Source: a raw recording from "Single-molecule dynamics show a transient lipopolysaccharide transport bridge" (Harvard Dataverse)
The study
The authors label one subunit of the machine (LptA, B, C, D or E) in bacteria, inferred to be live Escherichia coli, and film single molecules by TIRF microscopy, which lights only the side of each cell next to the coverslip. By general knowledge, these proteins carry LPS from the inner to the outer membrane.

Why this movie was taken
It is one of a series with arabinose dose labels 0, 1, 5, 15 and 30. These cells carry arabinose-inducible LptC(G153R), a mutant with disrupted binding to LptA, induced at dose label 5 (concentration unknown; the file name's '43min' is unexplained). Yellow to white: labelled LptC, an inner-membrane-anchored subunit (dye unknown). Blue: cell bodies from one inverted phase-contrast still taken about 26 s earlier and repeated, so it cannot show change and may be offset. 150 frames, 0.10 s apart, 0 to 15.2 s of a 51 s recording; no stimulus is recorded. Spot-rich 30.7 µm crop, 0.080 µm per pixel, smoothed, static background subtracted, fixed contrast, no bleach or drift correction. Brightness and spot counts cannot be compared between movies. Spots can vanish by bleaching, blinking or leaving the lit zone; some may be dye on the glass.

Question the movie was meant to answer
How do single LptC molecules behave when cells are induced to make LptC(G153R)?

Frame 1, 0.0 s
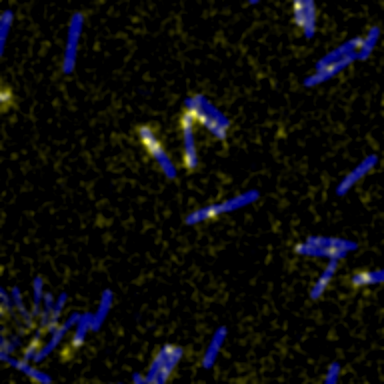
LptC is the inner-membrane partner in the machine that carries LPS to the outer surface of *E. coli*. From other work, the LptB2FG transporter uses ATP to pull LPS out of the inner membrane and passes it through LptC to LptA, which bridges the periplasm to LptD/E in the outer membrane. An LptC molecule locked into a complete bridge is tied to the slow outer membrane and should barely move, whereas one without that link could drift along the inner membrane. The G153R protein binds LptA poorly, so it probably competes for transporter sites without completing bridges. The experiment asks whether labelled LptC then moves more freely; the background does not say whether the label is on the normal or the mutant protein.

At the start, the cells carry detectable LptC very unevenly. One rod holds a bright group in one half, neighbouring touching cells have several foci along their edges and near their ends, a longer cell has one clear focus away from its poles, and several rods show almost none. Merged foci may contain several molecules. Patches outside the cell bodies could be dye on the glass or offset from the earlier still. One frame cannot separate anchored from mobile LptC; the coming seconds must.

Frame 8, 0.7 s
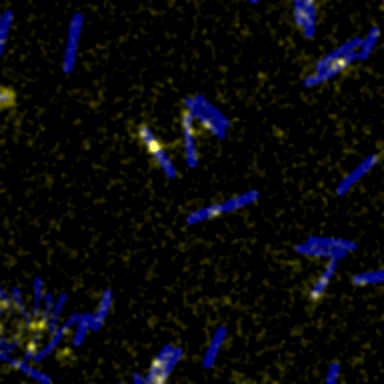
LptC now shows two kinds of behaviour, even within a second. In the brightest rod, the group resolves into a strong focus that keeps nearly the same place along the cell, with a weaker one closer to the pole. The longer cell's focus also stays within a few tenths of a micrometre, nearly vanishing at 0.5 s and returning at almost the same site. Such confinement is what LptC held in a bridge to the outer membrane would show, although slow inner-membrane diffusion or a cluster could look similar over so short a time.

Elsewhere LptC is less persistent. The thin cell loses its far-end focus, while a focus at the pole of one cell in the touching group disappears between 0.2 and 0.4 s and signal appears toward the pole of the small rod nearby. These changes could be mobile LptC moving through or out of the lit membrane, but bleaching and blinking fit equally well, so they do not yet demonstrate release from LptA.

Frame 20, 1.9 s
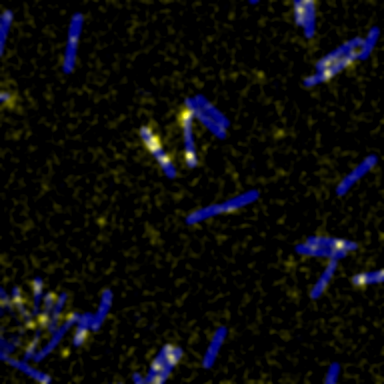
LptC in several cells now redistributes along the membrane within a second, as expected if some of it is free to diffuse in the inner membrane. In the thin cell beside the brightest rod, one focus stays near mid-cell from about 0.9 to 1.3 s, then LptC appears stepwise toward the far end, about 1.4 µm away by 1.9 s, while signal near the opposite end stays put but flickers. LptC held by an outer-membrane-linked bridge should not travel that far. Half of the distance, however, is a single 0.7 µm jump between 1.4 and 1.5 s, fast for an inner-membrane protein, so a hand-over between two molecules is as likely as one unbridged molecule moving after a pause.

The brightest rod qualifies my earlier reading of one confined focus: LptC there blurs at 1.3 s and resolves into several foci at 1.5 s, so several molecules overlap. Another focus appears abruptly in its other half at 0.9 s and then stays within about half a micrometre, so slow LptC is present too. In the isolated rod farthest from the clusters, dim LptC appears at 1.0 s and also stays within about 0.4 µm. The longer cell loses its focus by 0.9 s, and faint signal appears about 1 µm away at 1.7 s, possibly another molecule. None of this yet ties the mobility to G153R.

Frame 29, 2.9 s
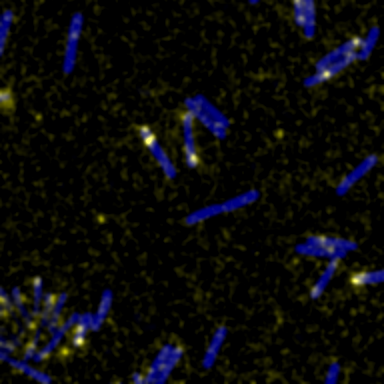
LptC continues to rearrange quickly within cells but also lingers in places, so mobile and slower behaviour probably coexist. In the brightest rod it occupies three sites at 2.0 s; by 2.2 s the far-half focus is gone and signal concentrates nearer the other end. From 2.4 s a strong focus then holds nearly still beside weaker polar signal. The abrupt loss could be fast diffusion or bleaching. The pause could reflect a bridge to LptA, transient binding or replacement by another molecule.

The thin cell complicates the trajectory noted earlier: LptC reaching its far end stays there for about a second, spreads along roughly 1 µm at 2.6 s, then regathers near the pole. That favours several mobile molecules overlapping, or one moving during exposure, over a fixed complex. Two off-cell spots hardly move, so stage drift cannot explain these changes. The touching cells at the bottom lose most foci, by bleaching or escape from the lit membrane.

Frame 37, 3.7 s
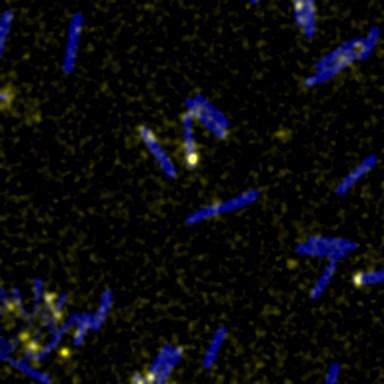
LptC lingers at cell ends in this interval, but a pole is a poor place to distinguish anchoring from diffusion, because a mobile molecule exploring the curved cap can look stationary. The thin cell keeps signal at its far end throughout. Its near-end LptC, almost dark at 3.0 s, recovers by 3.1 s at nearly the same place, peaks at 3.2 s and fades by 3.6 s as the far end brightens, so blinking or a short excursion out of the lit zone is likely there. The two ends lie about 3.5 µm apart, and crossing within 0.1 to 0.2 s would be implausibly fast for an inner-membrane protein, so the cell holds at least two labelled molecules and independent loss or local gathering is likelier than transfer.

In the brightest rod, the LptC focus that held from 2.4 s shifts about half a micrometre toward the pole by 3.4 s, then fades to a faint remnant by 3.7 s. Overlapping slow molecules followed by bleaching or exit would fit; release from LptA is not shown. In the isolated rod, dim LptC that had stayed within about 0.4 µm creeps roughly 0.6 µm by 3.7 s, which fits slow inner-membrane diffusion better than a lasting bridge. An off-cell spot also vanishes, so loss needs no membrane event.

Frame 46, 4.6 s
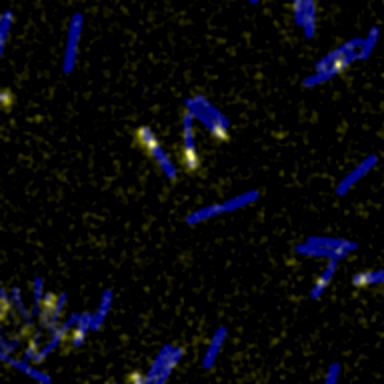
LptC in the brightest rod reappears, so its dimming at 3.7 s was not simply permanent bleaching, as I had allowed. The rod is almost dark at 4.0 s, then at 4.2 s a strong focus appears near mid-cell and shifts about 0.7 µm toward the pole by 4.6 s as polar signal grows. The same molecule could have blinked or circled back from the unlit side, or another could have entered. The poleward shift favours diffusing LptC over a stationary bridge.

The adjoining pair gives a path with fewer gaps: LptC there glides about 1 µm along the cell edge to its tip between 3.6 and 4.4 s, in small steps, as an unbridged molecule in the inner membrane could. In the small rod, polar signal at 3.9 to 4.1 s is succeeded by a focus about 1.2 µm inward at 4.5 s, although continuity is lost between them.

The longer cell offers the contrast. Its LptC stays within about 0.4 µm just off mid-cell from 3.7 s, peaks at 4.3 s, then vanishes by 4.5 s. That steadiness could reflect a bridge to the outer membrane, but its duration is too short to prove one.

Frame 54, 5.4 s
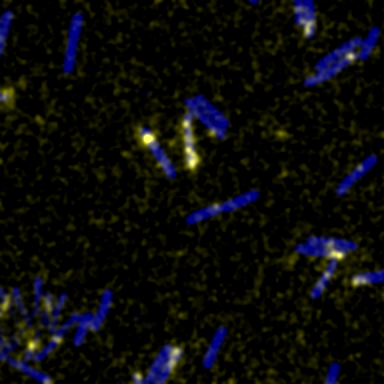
Neighbouring cells hold LptC in contrasting states. In the brightest rod, the focus completes its poleward shift by 4.9 s, then stays within about 0.3 µm while fainter polar signal comes and goes and the focus strengthens by 5.3 s. That tempers my emphasis on diffusion there: the earlier shift may have ended in transient capture, perhaps on a bridge to the outer membrane, or another slow molecule may have joined.

In the thin cell, LptC near the far end is slow but not fixed: its main focus creeps inward until, by 4.8 to 5.1 s, it lies about 1 µm from that pole, while weaker signal appears about 4 µm away, at the end touching its neighbours. By 5.4 s signal lines most of the cell's length. Several mobile inner-membrane molecules, blurred within each exposure, explain this better than one crossing the cell or one bridged complex.

The adjoining pair's end focus barely moves, then fades from 5.0 to 5.3 s. Exit from the lit membrane or successive bleaching could explain that, so the loss does not show release from LptA.

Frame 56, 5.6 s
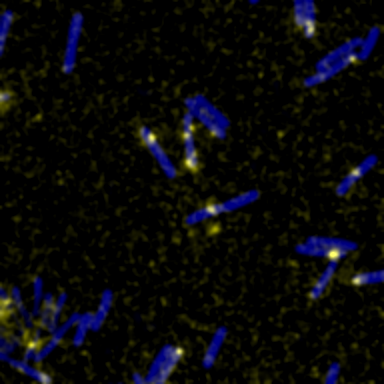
LptC in the brightest rod probably includes at least two slow or captured molecules at one site. The focus stays put through 5.5 s, then dims sharply by 5.6 s, leaving a weaker focus only about 0.2 µm away. One of two overlapping molecules bleaching or blinking would explain both the drop and the small shift, with no need for release from LptA.

The thin cell's lengthwise signal resolves at 5.5 s into four LptC foci, two in each half, which supports several molecules sharing the membrane rather than one fast traveller.

In an isolated short rod, a brightening LptC focus shifts about half a micrometre along the cell in 0.2 s, consistent with inner-membrane diffusion though noise and short tracking limit this.

The longer cell's LptC brightens at 5.6 s, about 0.4 µm from the faint signal at 5.4 s. It could be slow and blinking, or a new arrival; a spot appearing simultaneously outside that cell, perhaps dye, shows sudden appearance alone is not evidence of binding.

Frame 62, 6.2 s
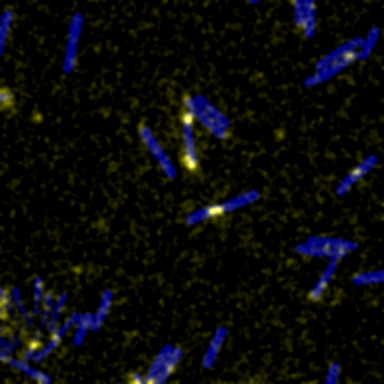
LptC in the brightest rod now reveals itself as at least two molecules, supporting my reading at 5.6 s. The merged signal near the pole strengthens at 5.9 s and splits into foci about 0.7 µm apart at 6.0 s. The inner one is lost first and the polar one nearly gone by 6.2 s. Stepwise bleaching fits, but so does movement out of the lit membrane.

The thin cell shows three LptC sites at once at 5.9 s, although the one where it touches its neighbours could belong to them. Its intermediate focus creeps roughly 0.6 µm toward that end from 5.7 to 6.2 s, slow enough to be inner-membrane diffusion and more mobile than a stable bridge to the outer membrane should allow.

The longer cell keeps LptC within about 0.4 µm, but its focus brightens and elongates along the cell by 6.2 s. A second molecule has probably entered or recovered from a dark state, so persistence there need not mean one bridged molecule.

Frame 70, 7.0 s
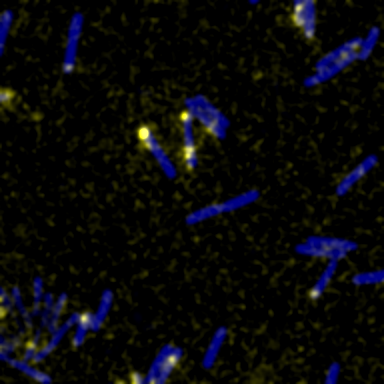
LptC in the longer cell disappears in stages, supporting the two-molecule reading. Its elongated signal shows two lobes roughly 0.5 µm apart at 6.3 s, becomes one compact focus at 6.5 s, then weakens and is essentially gone by 6.9 s. Two slow molecules coming close and then bleaching would fit, as would one bleaching after the other; neither requires release from LptA.

The brightest rod regains LptC, which then moves: a focus about 1 µm from the pole at 6.4 s shifts in small steps by about 0.7 µm to reach the pole by 6.9 s, growing strong there by 7.0 s. That path fits a molecule diffusing in the inner membrane and then lingering at the cap, although the brightening means others may have joined or recovered from a dark state, or that a slower molecule blurs less.

The thin cell contains both behaviours. LptC in its far half changes between one and two sites up to about 0.8 µm apart from frame to frame, too fast for one inner-membrane protein, so several overlapping molecules are likelier. The focus near its neighbours stays within roughly 0.4 µm. The earlier creep there has slowed, through capture or confinement by the pole.

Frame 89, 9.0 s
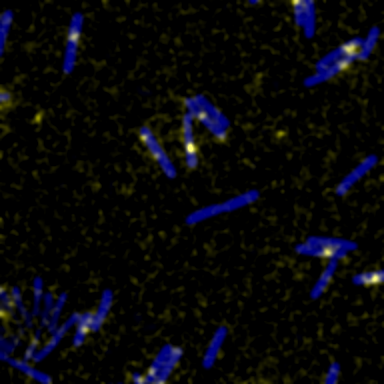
LptC occupies several sites along the brightest rod, so it is not one bridged complex, but single foci there still pause. Its polar focus is replaced by 7.3 s by two weaker foci about 1.6 µm apart. A far focus then appears and stays within about 0.3 µm from 7.4 to 8.1 s, nearly 3 µm from LptC near the pole; by 8.4 s it is gone and another lies between. Mobile molecules that pause would fit, and blinking of several slower ones could mimic some of this.

The thin cell loses LptC beside its neighbours as its far half brightens by 7.3 s. A 3 µm crossing in 0.3 s is implausible, so different molecules are likelier. LptC in that half separates into two sites about 1 µm apart at 8.2 to 8.4 s, and from 8.6 s one focus well away from the pole stays nearly still.

The isolated rod farthest from the clusters shows slow LptC, not a fixed complex. At 7.3 to 7.8 s it holds three dim foci; two come together by 8.0 s, and the remaining focus then drifts about 0.6 µm by 9.0 s, as slow inner-membrane diffusion would allow. The longer cell shows no clear focus, making bleaching more plausible.

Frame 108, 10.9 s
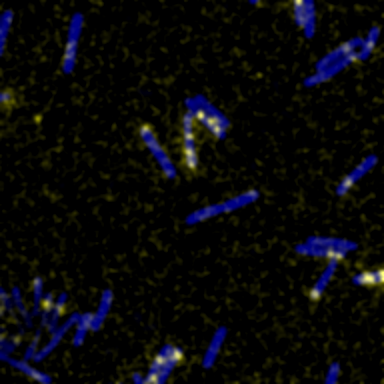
LptC in the longer cell now gives the nearest thing to an immobile complex. A dim focus at one pole, visible from about 9.3 s, stays within roughly 0.1 µm to 10.9 s, as still as spots stuck to the glass. A bridge to the outer membrane would look like this, but so would dye on the glass or LptC trapped at the cap; in other work new LPS enters the cell cylinder and division site but not old poles (PMC11898776), which makes an active export bridge there less likely. The same cell corrects me, since LptC is also visible again off mid-cell at 9.3 s, so bleaching had not emptied it. That focus is lost after 9.7 s, then one holds almost still about 0.9 µm closer to the other pole at 10.3 to 10.6 s before fading.

The isolated rod's LptC keeps drifting: after fading at 9.3 s it shows two foci at 9.7 s, one about 0.6 µm beyond its earlier place by 10.0 s, and two again at 10.9 s, so mobility is likely but a single path is not secure.

In the thin cell the inner focus stays within 0.2 µm until 9.7 s, then by 10.0 s LptC spans most of the cell, probably as several mobile molecules. The adjoining pair's end focus holds within about 0.4 µm from 9.8 to 10.3 s, then moves about half a micrometre inward by 10.6 s, so its pause was not a lasting LptA bridge if this is one molecule.

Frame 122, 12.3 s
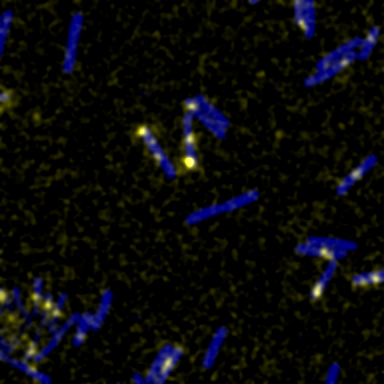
LptC keeps concentrating at cell ends while molecules elsewhere remain mobile, so some LptC is probably pausing in a population that otherwise diffuses in the inner membrane. In the brightest rod, polar LptC persists throughout within about 0.5 µm, but it stretches inward at 11.4 s, compacts by 11.8 s, dims at 12.1 s and recovers. Fainter LptC appears near the opposite end at 11.1 s and about 2.4 µm from the polar focus at 12.3 s. Several molecules probably share this cell, so the lasting focus need not be one bridged complex. The longer cell's dim polar focus, by contrast, still has not visibly moved, though dye on the glass would behave the same way.

The thin cell shows a sharper switch: LptC lies mostly in its middle at 11.8 s, then a strong, compact far-end focus appears by 12.0 s and barely moves to 12.3 s. Capture by LptA would suit this, but so would overlapping molecules, dye recovery or confinement by the curved pole.

A short isolated rod's LptC first moves about 0.6 µm toward its end by 11.4 s. Two foci about 1 µm apart then coexist at 11.7 and 11.8 s, and the inner one persists near mid-cell to 12.3 s, so at least two molecules, not one long traveller, account for the change.

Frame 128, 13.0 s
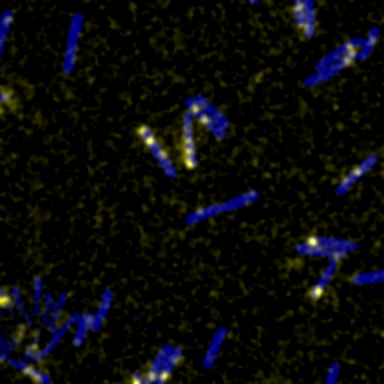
LptC in the brightest rod pauses at two sites at once, about 2.4 µm apart, so brief capture is not confined to a pole, where curvature can mimic anchoring. From 12.3 to 12.8 s its polar focus and a mid-cell focus each stay within about 0.3 µm. Both weaken by 12.9 s, and at 13.0 s a strong focus lies roughly 1 µm inside the pole beside remaining polar signal. One polar molecule could have diffused inward, but another may have entered or recovered.

The thin cell's LptC weakens the capture reading I allowed at 12.1 s: its compact far-end focus dims by 12.5 s, rebrightens at 12.8 s, then spreads along about 1.3 µm by 13.0 s. Mobile molecules gathering and dispersing would explain this better than one stable bridge.

In the adjoining pair, a second LptC focus appears at 12.8 s about 1 µm from the end focus, and both creep less than 0.5 µm. Slow diffusion and brief LptA binding remain indistinguishable there.

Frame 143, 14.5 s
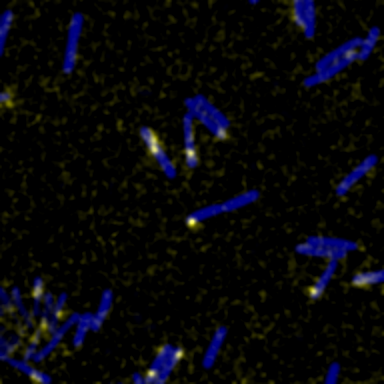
LptC in the brightest rod is clearly a population of molecules, one of which seems to switch from pausing to moving. At 13.5 s it occupies at least four sites from pole to pole, more than I had counted there. The mid-cell focus keeps within about 0.3 µm to 13.7 s, so it has paused for more than a second well away from a pole, long enough to suggest capture, perhaps on an LptA bridge. It then dims and appears progressively nearer the pole, about 1.5 µm along by 14.3 s, while the polar focus is still present at 14.1 s and fades by 14.2 s. If this is one molecule, its hold ended and it diffused in the inner membrane. The pace is fast for such a protein, however, so a hand-over between dim molecules remains possible. By 14.5 s two foci lie along that half.

The thin cell holds LptC at two sites about 1 µm apart at 14.3 to 14.4 s; the inner one fades as the outer one brightens, so a second molecule is likelier than a shift.

In the small rod below a touching pair, the end focus nearly vanishes at 14.0 s but returns within about 0.3 µm, which fits blinking of a confined or bridged molecule, or polar trapping. The longer cell's sudden polar focus at 14.4 to 14.5 s could be an arrival, recovery from a dark state, or dye.

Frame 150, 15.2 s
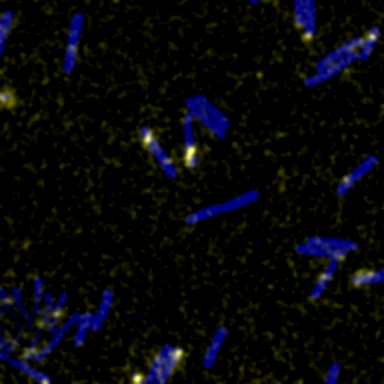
LptC is lost from one cell end and probably moves away from another, so polar dwelling here need not mean a lasting bridge to the outer membrane. In the small rod below the touching pair, the end focus stays strong to 14.9 s, stretches inward as it dims at 15.0 s, and by 15.2 s LptC appears about 1.3 µm up the rod. That weakens the confined or bridged reading I allowed there: inner-membrane diffusion after a pause fits, although signal at the junction with its neighbours at 14.7 s shows that another molecule could account for the later focus.

The longer cell's polar LptC shifts no more than about 0.3 µm before it is gone by 14.8 s, after only about 0.4 s in view, so bleaching, blinking or exit remains likelier to explain it than a demonstrated release from LptA.

LptC in the thin cell stays within about 1 µm of its far end but repeatedly stretches and regathers, which suggests polar trapping of mobile molecules. In the brightest rod LptC recompacts into one focus about 1 µm inside the pole, with a faint second focus a little over 2 µm away by 15.2 s.

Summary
LptC passes LPS from the inner-membrane transporter to LptA. A molecule in a complete bridge should be nearly still, tied to the slow outer membrane, while an unbridged one can diffuse in the inner membrane. There is precedent: when a colicin links the inner-membrane protein TolA to the outer membrane, TolA slows to outer-membrane-like mobility (PMC5852019). LptC(G153R) binds LptA poorly and probably occupies transporter sites without completing bridges.

Throughout, most LptC moved, slowly, and paused along the way. In the adjoining pair it glided about 1 µm to the cell tip from 3.6 to 4.4 s. In the isolated rod it stayed within about 0.4 µm from 1.0 s, then crept away by 3.7 s, and drifted again from 8.0 s. The brightest rod held several molecules, at four sites at 13.5 s; its mid-cell focus paused from 12.4 to 13.7 s, then seemed to move 1.5 µm toward the pole. The thin cell's inner focus paused from 8.6 to 9.7 s before LptC spread along the cell. The longer cell kept LptC just off mid-cell in separate spells, and a dim focus at one pole stayed fixed from about 9.3 to 13 s. Overlap and blinking leave many paths uncertain.

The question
The movie answers it partly. Automatically linked paths of at least 0.7 s inside cells give a median diffusion coefficient of about 0.06 µm²/s (87 paths), against zero for spots on the glass (14 paths). Only about a tenth of the paths in cells were nearly still, against about four fifths on the glass. LptC in these induced cells is therefore mostly mobile, with pauses of up to a second or so and few lasting anchors. Crowding can corrupt the linking, so these values are approximate.

The same measure in two uninduced movies gave slightly slower LptC (about 0.04 to 0.05 µm²/s) and more nearly still paths (21 to 28%). Two other dose-5 movies gave about 0.05 µm²/s and 11 to 21%, and one dose-1 movie gave 0.07 µm²/s and 10%. This leans toward less anchoring after induction, but the ranges meet, mobility does not rise in order with dose, and dye under cells could count as still. The movie cannot show that G153R caused the mobility, or that pauses are LptA bridges: TonB, another inner-membrane protein, was confined to about 0.27 µm even without its outer-membrane partner's ligand (PMC5147803). More movies per dose, wild-type LptC induced equally, and knowledge of which LptC is labelled are needed.

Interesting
1. LptC repeatedly lingers at poles, where it stretches and regathers (thin cell, 13.0 to 15.2 s). In other work new LPS is inserted along the cylinder and at the division site, not at old poles (PMC11898776), so these pauses are probably not active export bridges. Mobile molecules may be retained there, or curvature may shorten their projected paths. Confidence that it recurs is moderate; the cause is unknown. Simulating diffusion on a rod and tracking an unrelated inner-membrane protein would test this.

2. In the longer cell, LptC reappears several times (0.0, 3.7, 5.6 and 9.3 s) within about 0.9 µm of a slight waist in the cell outline, always on the same side. This could be a slow, blinking complex or a favoured LPS export region beside a division site. Confidence is low, from one cell. Co-imaging LptD and FtsZ over longer times would help.

3. The longer cell's fixed polar focus is the only LptC signal here clearly in one cell that is as still as spots on the glass for nearly 3 s. It could be a bridged complex, but stuck dye is at least as likely. An unlabelled strain given the same dye would show how often this occurs.

4. Detectable LptC differs between cells: some rods stay nearly dark while neighbours keep several foci. Expression, labelling or contact with the lit zone could vary, and arabinose induction can itself be uneven between cells. Confidence in the difference is good, but low for its cause. An induction reporter with total-LptC staining, compared with mobility cell by cell, would separate these.

